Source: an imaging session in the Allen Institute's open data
# Familiar pictures hold VIP interneurons down, some far more than others

VIP interneurons in visual cortex are best known for reporting the state of the animal: they become active when a mouse runs or is aroused. In this mouse, their population activity depended about as much on which picture was being flashed. Eight well-learned photographs held the population at a graded series of sustained levels, with nearly a threefold range from lowest to highest during running. Two visual areas ranked the pictures almost identically. Running widened the differences, and the picture could then be identified from VIP cells alone about three times in four.

Yet no picture raised the population's average above its level on an empty grey screen. The simplest reading is that arousal pushes these cells up, and that each picture holds them down by a characteristic amount. The cells nearest the cortical surface were held low by all eight pictures and distinguished them only faintly.

## The cells and the experiment

VIP cells, named for the vasoactive intestinal peptide they make, are inhibitory neurons whose main targets are other inhibitory neurons. Other work has shown that they suppress somatostatin cells, which in turn inhibit the excitatory pyramidal cells. Somatostatin cells also inhibit VIP cells, so the two types compete. When VIP cells win, the local circuit is thought to become more sensitive. They favour weak, low-contrast stimuli and are suppressed by strong ones, while somatostatin cells show the opposite preference (Millman et al., 2020, eLife).

Here, calcium signals were imaged about 11 times a second in an adult male mouse, at four depths in primary visual cortex (V1) and four in the neighbouring lateromedial area (LM). The depths spanned 71 to 300 µm. This account covers 109 cell bodies, 51 in V1 and 58 in LM. Activity means the percentage by which a cell's fluorescence exceeded its own quiet baseline. It is a slow, indirect measure of firing, and noise alone reads as roughly 3%, so ratios between levels are approximate.

For an hour, a picture appeared for a quarter of a second every three quarters of a second, with grey in between. The same picture repeated, typically about a dozen times, and the mouse could earn water by licking when it changed. On 184 occasions a flash was omitted. Five minutes of grey came before and after the task, and a short repeated film ended the session. The pictures, called here by their catalogue numbers, were familiar from 44 earlier sessions.

The mouse worked for only 20 minutes, detecting 39 of 84 changes and licking on 3 of 12 no-change test trials. It then detected just 1 of the remaining 237 changes. It stayed alert, with a wider pupil than before, and ran in bouts for about half of the hour. Most of what follows therefore describes an aroused animal that had stopped responding to the pictures.

## Grey is the high state, and an omission briefly releases the cells

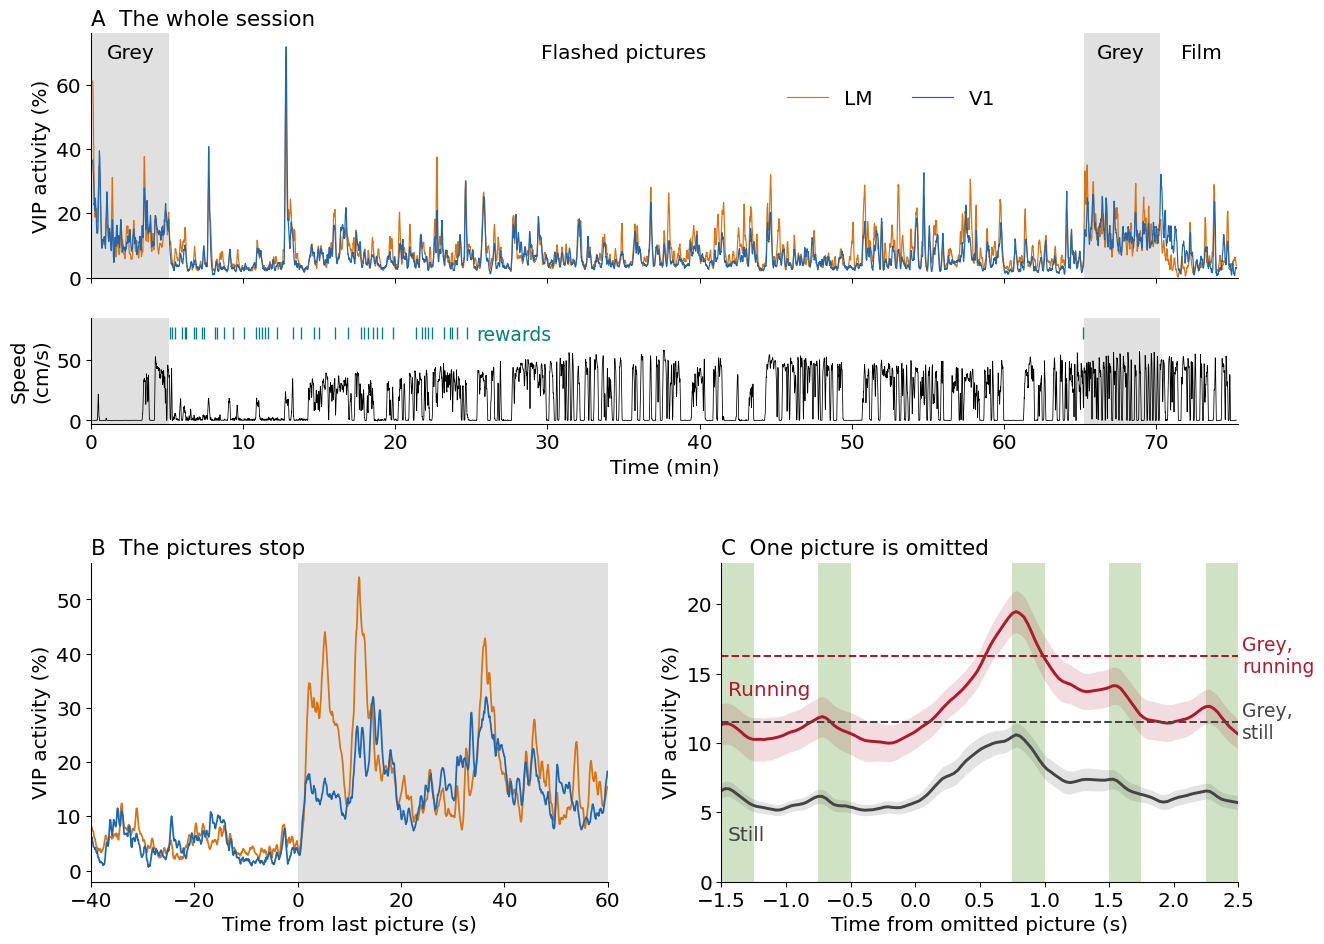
VIP cells were about twice as active on steady grey as during the pictures. With the mouse still, they averaged 11.5% on grey and 4.9% in the task. With the mouse running, the values were 16.3% and 8.7%. Of the 109 cells, 102 dimmed when the pictures began and 97 brightened when they ended. That final step occurred with little change in average speed or pupil size, and activity was still high five minutes later (panel B shows the first minute).

The same suppression appeared flash by flash (green bands in panel C). Seventy-one cells dipped after each picture and climbed during the gap, and only three did the reverse. When a flash was omitted, the climb continued until the next picture cut it off. Ninety-three cells rose significantly and none fell. The rise averaged 4.8 percentage points in V1 and 6.7 in LM. Such ramps are the standard behaviour of VIP cells with familiar pictures (Garrett et al., 2020, eLife).

In the still mouse, the ramp slowed as it neared the level that the cells held on grey, and peaked at 10.6%. In the running mouse it reached 19.6% and was still climbing at full speed when the next picture arrived. Because calcium lags behind spikes, firing had probably passed well above its grey rate by then. Cells with larger ramps also brightened more when the task ended (rank correlation 0.45). The ramp did not need the mouse to be working: it averaged 4.6 points before the animal gave up and 6.4 afterwards, when it also ran more.

Much of the omission response is therefore probably recovery from suppression. This agrees with electrical recordings in the same task, in which visual cortical neurons ramp smoothly through the moment of the missing picture (Nitzan and Buzsáki, 2025, Science Advances). The overshoot during running suggests something more, perhaps a rebound or an expectation signal. The cells also overshot after the very last picture, although the mouse had just collected its first reward in 40 minutes and resumed running.

## The picture sets the depth of suppression

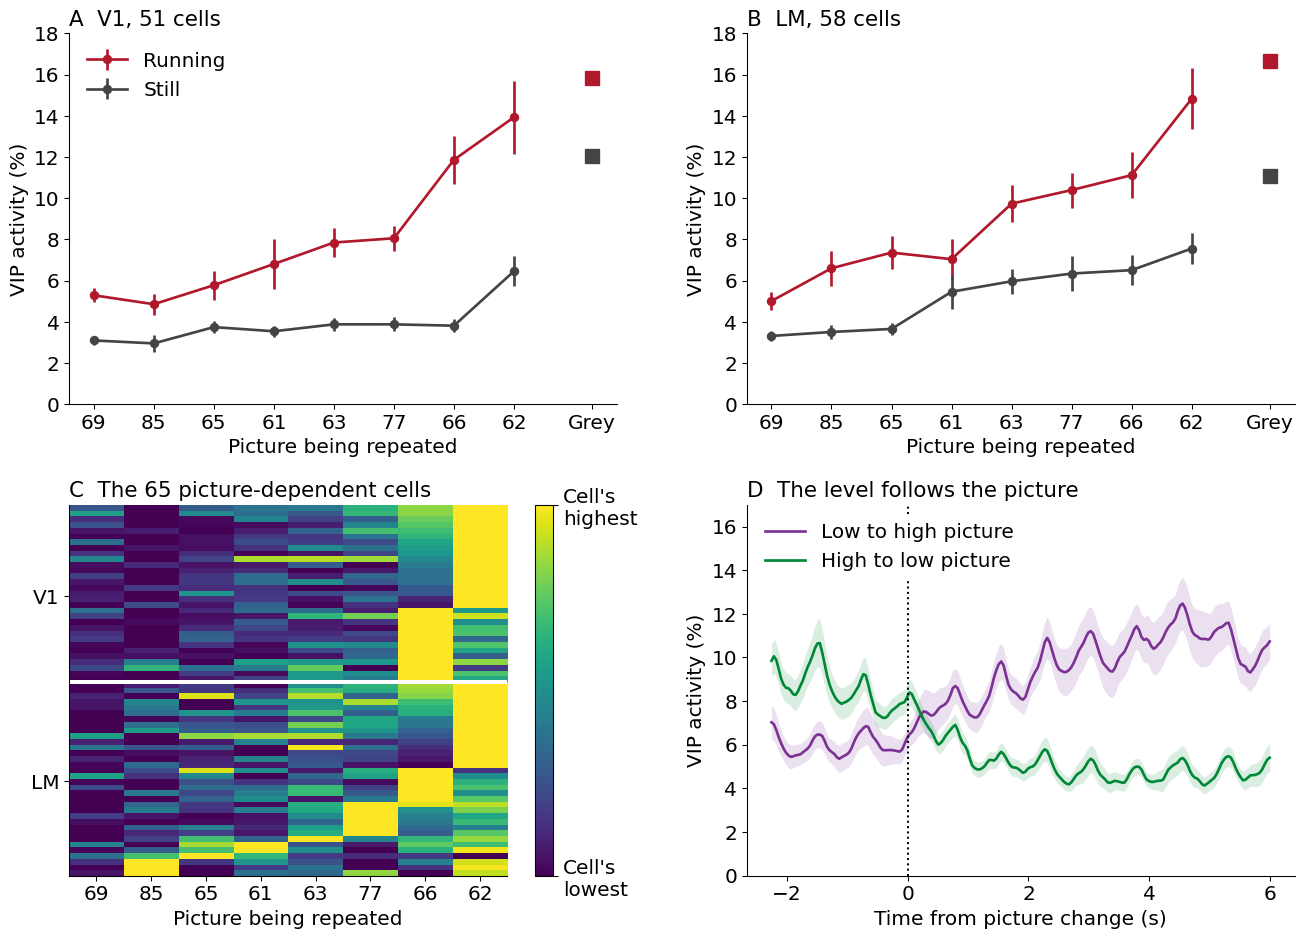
During running, the population sat at 5.1% under picture 69 and 5.8% under picture 85, but at 11.5% under picture 66 and 14.4% under picture 62. Picture 62 thus left the cells almost as active as no picture at all. The levels formed a graded series in which neighbours overlapped. Picture identity accounted for 30% of the variation between one series of repeats and another, against 3% with shuffled labels.

The eight levels agreed between V1 and LM (correlation 0.94) and between the first and second halves of the task (0.83). The mouse's speed and pupil size did not differ significantly between pictures, though its gaze differed slightly. Allowing for all three, and for brain motion and elapsed time, strengthened the effect. It also survived heavy subtraction of background fluorescence and removal of the ten most strongly modulated cells.

Sixty-five cells individually depended on the picture, and they agreed to a striking degree (panel C). All 31 in V1 were most active under either picture 62 or picture 66. In LM, 21 of 34 favoured those two, and the rest were spread over five others. A typical picture-dependent cell kept 75% of its grey-screen activity under its best picture and 26% under its worst. Eighteen did exceed their grey level under their best picture, so some cells may be excited as well as spared.

The level took a few flashes to settle (panel D). After a change from a low picture to a high one, the population covered about 40% of the distance with the first flash and 85% by the third. Slow calcium signals probably account for part of that delay. The change itself added only a small transient, of 1 to 2 points in a minority of cells, about three quarters of them in LM.

A plausible mechanism is that each picture recruits somatostatin cells to a different degree, depending on how much contrast it puts in the part of visual space that these cells serve. Neighbouring VIP cells would share that inhibition and so share a ranking. This is a guess, because neither the somatostatin cells nor the pictures' local contrast were measured. The agreement between areas also had limits. The film modulated 78 cells reliably, but its time courses in V1 and LM correlated at only 0.38.

## Running magnifies the differences between pictures

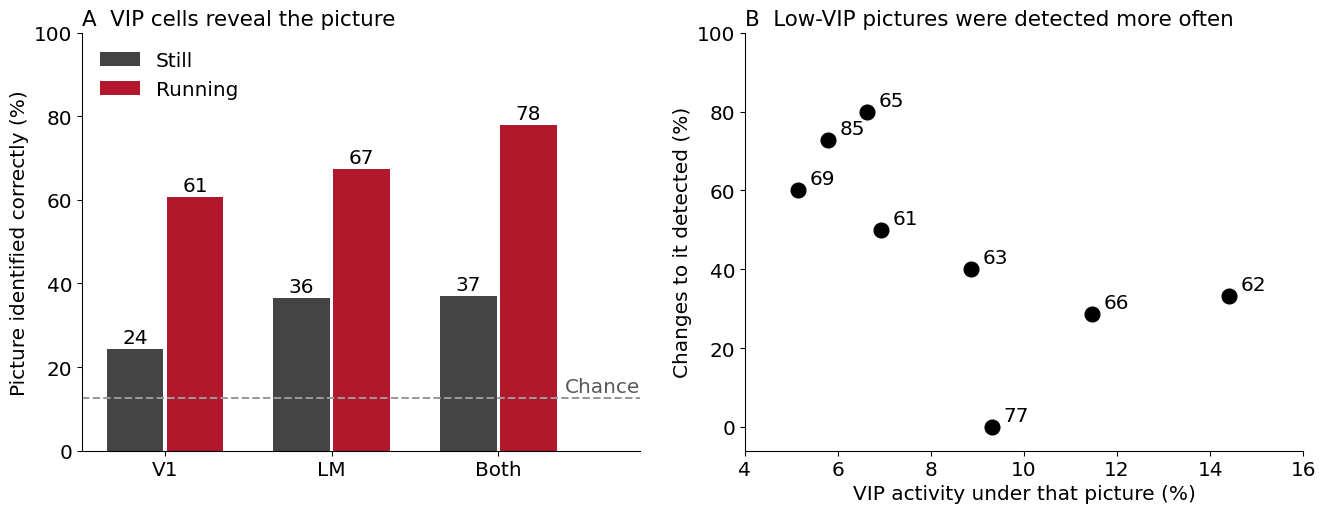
Sustained running did not add a fixed amount to VIP activity. It added 1.9 points under picture 69 and 7.4 under picture 62, scaling each picture's level by roughly 1.5 to 2.2. This interaction was clear in V1 (p < 0.001) and uncertain in LM. In V1 of the still mouse, seven of the eight pictures held the cells at 3 to 4%, close to the floor of the measurement. Picture 66 was among them, yet its level tripled when the mouse ran.

VIP cells also carried much more visual information during running (panel A). Once the level had settled, their activity over one flash and the following gap identified the picture in 78% of held-out cases, where chance is 12.5%. In the still mouse the figure was 37%. Speed, pupil, gaze and brain motion together managed only 16%. The population average alone gave 21%, so the cells' individual departures from the shared ranking carried much of the identity.

A threshold would explain this. If a suppressive picture holds VIP cells well below firing threshold, the extra excitation that comes with running has little effect. Under a milder picture, the same excitation produces spikes. The calcium indicator, which under-reports sparse firing, could exaggerate the contrast. Earlier work likewise found that the effect of running on VIP cells depends on the stimulus (Dipoppa et al., 2018, Neuron). Simple multiplication does not cover every case here: on grey, where the cells were already most active, running added less than 5 points.

## The most suppressive pictures were detected best

The ranking had an unexpected counterpart in behaviour (panel B above). While the mouse was working, it detected 28 of 43 changes to the four pictures that held VIP cells lowest, or 65%. It detected only 11 of 41 changes to the other four, or 27%. Across the eight pictures, the rank correlation between VIP level during running and detection was −0.81 (p = 0.02). It was −0.74 using only activity recorded after the mouse had quit, so licking and reward are unlikely to have created the relation.

This should not be taken to mean that VIP activity impairs vision. Activity just before a change did not differ between hits and misses (p = 0.41), and in other experiments, stimulating VIP cells improved contrast detection (Cone et al., 2019, eNeuro). A common cause is more likely. A picture that drives cortex strongly would be easy to notice and would also suppress VIP cells. With only 8 to 14 trials per picture, and a comparison that was not planned, this is a lead to test in other mice.

## Arousal acts slowly and can break through

The population followed pupil size more closely than running speed, with correlations of 0.41 and 0.23 during the task, slow drift aside. Much of that gap arose because the cells reflected whether the mouse ran rather than how fast: having run in the last few seconds correlated at 0.36. Seventy-two cells rose significantly with the pupil and 55 with running.

The cells were also slow to follow movement. Across 36 sustained starts from rest, speed reached half its peak in 0.6 seconds and the pupil in 1.1 seconds. The VIP population took 3.3 seconds, with wide variation between starts. The 419 rapid eye movements during the task produced no overall change in activity.

Thirty times during the task, the population surged above 20%. Twenty-eight of these surges came with locomotion. Eighteen fell under pictures 62 or 66, although those two filled only 24% of the time. About half of all surges, including most of those under the other six pictures, peaked within two seconds of an omission, against one in ten expected by chance. Many events that look like spontaneous bursts of arousal were therefore coincidences of an active animal and a permissive or missing picture.

The largest surge began without either kind of help from the screen. Thirteen minutes into the recording, under the fairly suppressive picture 61, the mouse licked without reward and began to run, and its pupil widened by 30%. The population rose to about 45% while the pictures kept flashing. A flash then happened to be omitted, and within a second activity doubled to a brief peak of 85% (lower in the smoothed trace of the first figure). It stayed above 30% for eight seconds in all, which included a second omission. Eighty-seven cells, in both areas and at all depths, exceeded the level they reached in the top 1% of the rest of the task.

The usually slow onset and the wide reach fit a diffuse modulatory input such as acetylcholine, though none was measured here. The one giant event suggests that such an input can lift the cells far above their grey level even while the pictures are still restraining them, and that they spent most of the hour far below their capacity.

## The shallowest cells are held low by every picture

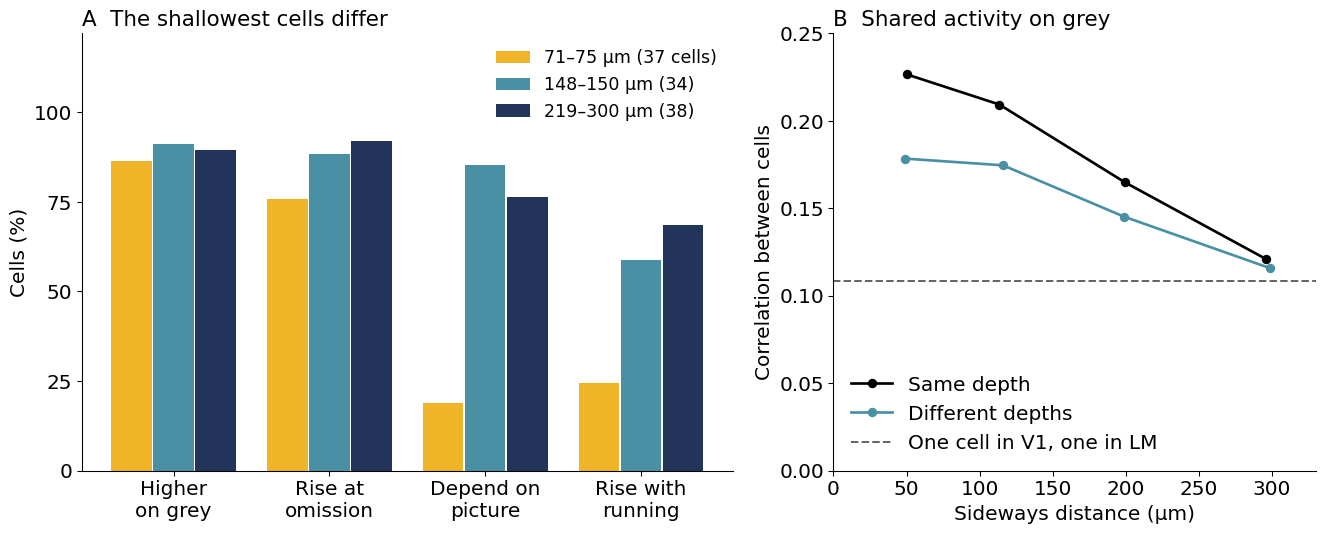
The 37 cells at 71 to 75 µm, from one plane in each area around the lower part of layer 1, behaved differently from the 72 cells below them (panel A). Only 7 individually showed a clear dependence on the picture, against 58 of the deeper cells. Only 9 rose with running, against 46. Clear picture dependence was similarly rare near the surface in both areas, at 3 of 15 cells in V1 and 4 of 22 in LM.

The shallow cells were nonetheless suppressed. During running they averaged about 11% on grey and only 4 to 7% under the pictures. Together they carried a faint copy of the deeper cells' ranking (correlation 0.85), over about a fifth of the range. Thirty-two brightened when the task ended, 28 rose at omissions and 31 joined the largest surge. Their omission ramps were small, with a median of 1.5 points, against 4.1 at about 150 µm and 6.6 deeper down.

These cells were only about half as bright above the background as the deeper ones, which shrinks their measured responses. Weak signals are unlikely to explain the whole difference, however. Among cells that brightened clearly on grey, at most about half of the shallow ones depended on the picture, against nearly all the deeper ones. Fifteen shallow cells actually dimmed during running, but small shifts of focus could cause that, so it is weak evidence of inhibition.

One guess is that every picture is enough to push the shallow cells close to their floor, so that only a longer gap or exceptional arousal releases them. They may also be a different subtype. Molecular subtypes of cortical interneurons differ systematically in how they follow behavioural state (Bugeon et al., 2022, Nature), but these cells' subtypes are unknown.

## Without pictures, neighbours still fluctuate together

On grey, VIP cells shared fluctuations beyond those explained by running and pupil size (panel B above). Pairs at the same depth and within 75 µm of each other correlated at 0.23. This fell to 0.12 beyond 250 µm, about the same as for one cell in V1 and another in LM (0.11). Pairs at different depths also became less alike with sideways distance, from 0.18 to 0.12, which argues against light simply spilling between neighbours. Heavier background subtraction lowered all these values but preserved the slope.

The same partnerships persisted in the task. Pairs that fluctuated together on grey also did so around their average responses to the pictures. The two patterns correlated at 0.61, against 0.08 with cell identities shuffled. Distance mattered less during the task, however, and not detectably in V1. Similarity of picture preference did not decline with distance within either 400 µm field, and it was only weakly related to coupling on grey (0.22).

These cells therefore seem to receive two kinds of shared input. One spans both areas and probably reflects the animal's state. The other fades over 200 to 300 µm and may come from nearby pyramidal cells or from connections among interneurons.

## What the session suggests

In this one mouse, VIP activity reflected the animal's state and the current picture together. Grey allowed high activity, each familiar picture lowered it by a characteristic amount, and running mattered most under the pictures that suppressed least. If these cells release pyramidal cells from inhibition, as other work indicates, and if the milder pictures are those that drive cortex weakly, arousal would boost the cortex most for weak scenes. Testing that requires recording somatostatin and pyramidal cells under the same pictures. New pictures would also be needed to tell whether the ranking comes from the pictures' physical properties or from weeks of learning them.

